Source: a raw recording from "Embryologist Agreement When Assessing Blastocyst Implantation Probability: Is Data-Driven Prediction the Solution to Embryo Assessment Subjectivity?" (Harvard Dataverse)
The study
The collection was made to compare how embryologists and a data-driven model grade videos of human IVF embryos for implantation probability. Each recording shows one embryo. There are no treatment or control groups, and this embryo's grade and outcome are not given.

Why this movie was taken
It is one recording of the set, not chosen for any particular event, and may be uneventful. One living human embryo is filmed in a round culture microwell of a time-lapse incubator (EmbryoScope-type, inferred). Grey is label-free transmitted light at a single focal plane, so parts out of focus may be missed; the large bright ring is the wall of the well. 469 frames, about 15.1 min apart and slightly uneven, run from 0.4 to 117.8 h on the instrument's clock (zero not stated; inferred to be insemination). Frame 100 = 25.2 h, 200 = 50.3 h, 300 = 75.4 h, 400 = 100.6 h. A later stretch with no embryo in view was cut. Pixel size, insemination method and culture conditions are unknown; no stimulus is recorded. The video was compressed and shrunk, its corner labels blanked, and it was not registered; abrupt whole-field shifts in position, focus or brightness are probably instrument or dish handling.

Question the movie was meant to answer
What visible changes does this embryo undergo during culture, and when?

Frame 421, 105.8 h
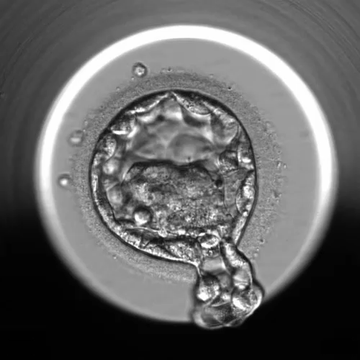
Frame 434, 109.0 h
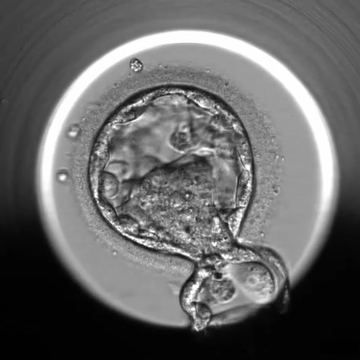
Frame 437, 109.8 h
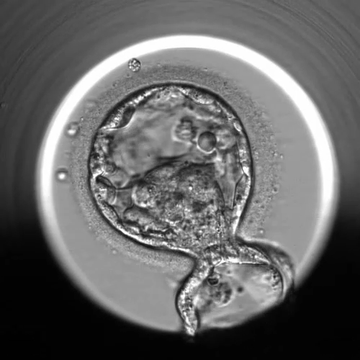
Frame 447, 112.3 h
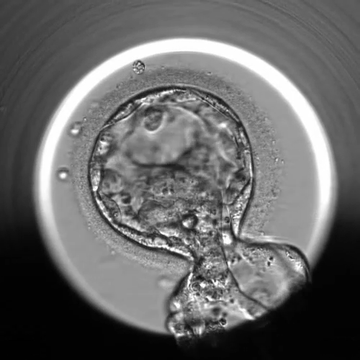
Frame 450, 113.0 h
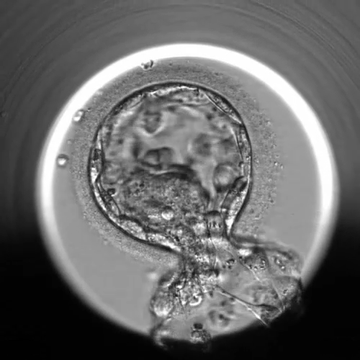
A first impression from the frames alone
The two halves of the hatching blastocyst seem to become hydraulically separate once tissue fills the neck. Seen: at 101.5-102.2 h, with clear space still reaching the neck, the bulb collapses while the encased cavity narrows and the rim thickens. At 114.0-114.3 h, with granular tissue in the neck since about 112 h, the sac loses most of its clear space but the encased cavity stays open with only slack, creased walls. The sac also reopens within about 30 min. Inference: the granular tissue, whether inner cell mass or folded trophectoderm, may act as a plug or slow valve, so a leak in the freed wall no longer drains the main cavity. A small breach could then give two chambers that collapse and refill at different rates, which would slow pressure-driven exit. The notes describe each collapse but do not make this comparison.

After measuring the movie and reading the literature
Escaped half deflates while trapped half stays open
In one hatching human embryo, the part that had squeezed out through a small hole in its shell abruptly deflated four times without a detectable large loss from the part still inside, a pattern already reported in mouse embryos that hatch in a figure-of-eight.

The decisive tests could not be run: no dye, one focal plane, no second breached embryo (0 of 3 other movies), and no collapse that combined an open neck with an outer fluid sac. What follows concerns one embryo.

A straight channel appears in its zona between frames 267 and 268, about 67 h, probably a laser opening. The blastocyst later herniates there and becomes a figure-of-eight.

The first reader contrasted a shared collapse near 102 h with a sac-only collapse near 114 h. Both are seen. At the first, the encased clear fraction fell 66% and its radius shrank by about 1 px before recovering. At frame 455 the sac's clear area fell 54% while the encased fraction changed by -4%. This is one of four such sac losses, at frames 440, 451, 455 and 466. In 0 of 4 did the encased fraction leave its late null range, at any of the five thresholds tried. These are also the four largest spring-backs of the embryo in the well, so the sac truly lost turgor; focus change is not the cause.

Several things count against clean separation. The encased measure would miss losses under about 30%. Clear fraction fell about 25% over frames 439-441. It also fell just before two events, at 450 and 454, and radius dipped at 466. The encased wall goes slack at 455-458. As the sac refills from 456 to 465, encased radius and clear space decline, although tilt could contribute. A slow path fits better than a seal.

Three corrections matter. Tissue crosses the neck from about 106.5 h, not 112 h. The sac takes roughly 1.5 h to recover, not 30 min. And the first collapse is a poor comparator: the main cavity began narrowing at 405, before most of the protrusion loss, when the protrusion was a few bulky cells rather than a fluid chamber. It looks like an ordinary blastocyst collapse. The contrast therefore cannot show that plugging caused the change.

The phenomenon is established. In mouse figure-of-eight blastocysts, outside collapse occurred in 64 of 74 and inside collapse in 0 of 74; the authors say human videos confirm the behaviour and propose inside-to-outside flow and lack of zona resistance. Inner cell mass trapped in a small laser hole is described in humans. What is left as new is a paired, frame-by-frame measurement in one human embryo. The neck as a switch or valve is untested.

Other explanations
1. The two collapses are different processes: event 1 an ordinary whole-blastocyst collapse that draws the protrusion back, later events leaks in an unsupported outer wall. For: encased narrowing at 405 precedes most of the protrusion loss; no outside fluid chamber then. About 80% likely as a description; it is compatible with a slow neck but removes the comparison as evidence for it.
2. The inside lost a moderate share that one plane and a noisy measure missed, so the neck is not specially resistant. For: detection limit about 30%; slack wall at 455-458; -25% over 439-441. Against: 455 and 466 lose 54% and 40% outside with -4% and +8% inside; three-before/two-after radius fell at 0 of 4. About 35% likely.
3. Sac contraction pushes fluid inward through an open neck. For: radius step +0.75 px at 455 (null -0.10, SD 0.24). Against: no such clear rise at the others (-0.37 at 466), the wall is slack, and the embryo moved 12 px. About 10%.
4. Focus, projection or handling. Against: ring-registered spring-back at all 4 and visible change of sac shape. Under 5% as the cause of the sac losses. Part of the sac lies over the dark well wall and is not measured.

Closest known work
PMC5383253 (opened), the nearest: mouse figure-of-eight hatching, two blastocoels divided by the zona, opening 25 um or less. Outside collapse in 64/74 (median 2 per embryo), inside collapse in 0/74. The authors say earlier human videos confirm the behaviour (Kirkegaard 2013, not opened) and propose that water flows from inside to outside and that the outer half expands readily because the zona does not resist it. Same: repeated outside-only collapse. Differs: mouse; 50% area threshold; no paired frame-by-frame measurement or neck-occupancy test in the passages read. Left as new: only that paired measurement, in one human embryo.
PMC5760060 (opened): human figure-of-eight blastocysts with inner cell mass trapped in a 25-30 um laser hole. Same: plug-like arrangement. Differs: outcomes study, no cavity dynamics in passages read.
PMC4682972 (opened): mouse figure-of-eight hatching with two blastocoels, inner cell mass splitting, lower hatched rate. Differs: no paired collapse measurement in passages read.
PMC6993169 (abstract opening only): human spontaneous collapse and outcome.

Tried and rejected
Phase correlation failed in the first script and was then used only to start a minimised match to the bright well ring. A sac mask that included the well-wall band was replaced by background subtraction; the new mask still includes a strip of zona. The correlation of sac area with encased radius over frames 433-469 (r = -0.91) was not taken as proof of transfer (frame-to-frame only -0.24). The first null (40 windows, SD 24%) mixed in early frames with strong growth, so a late-only null and five thresholds were run; the conclusion held but gave a detection limit of about 30%. The radius rise at 455 was not taken as inward flow. Looking for another breached embryo failed.

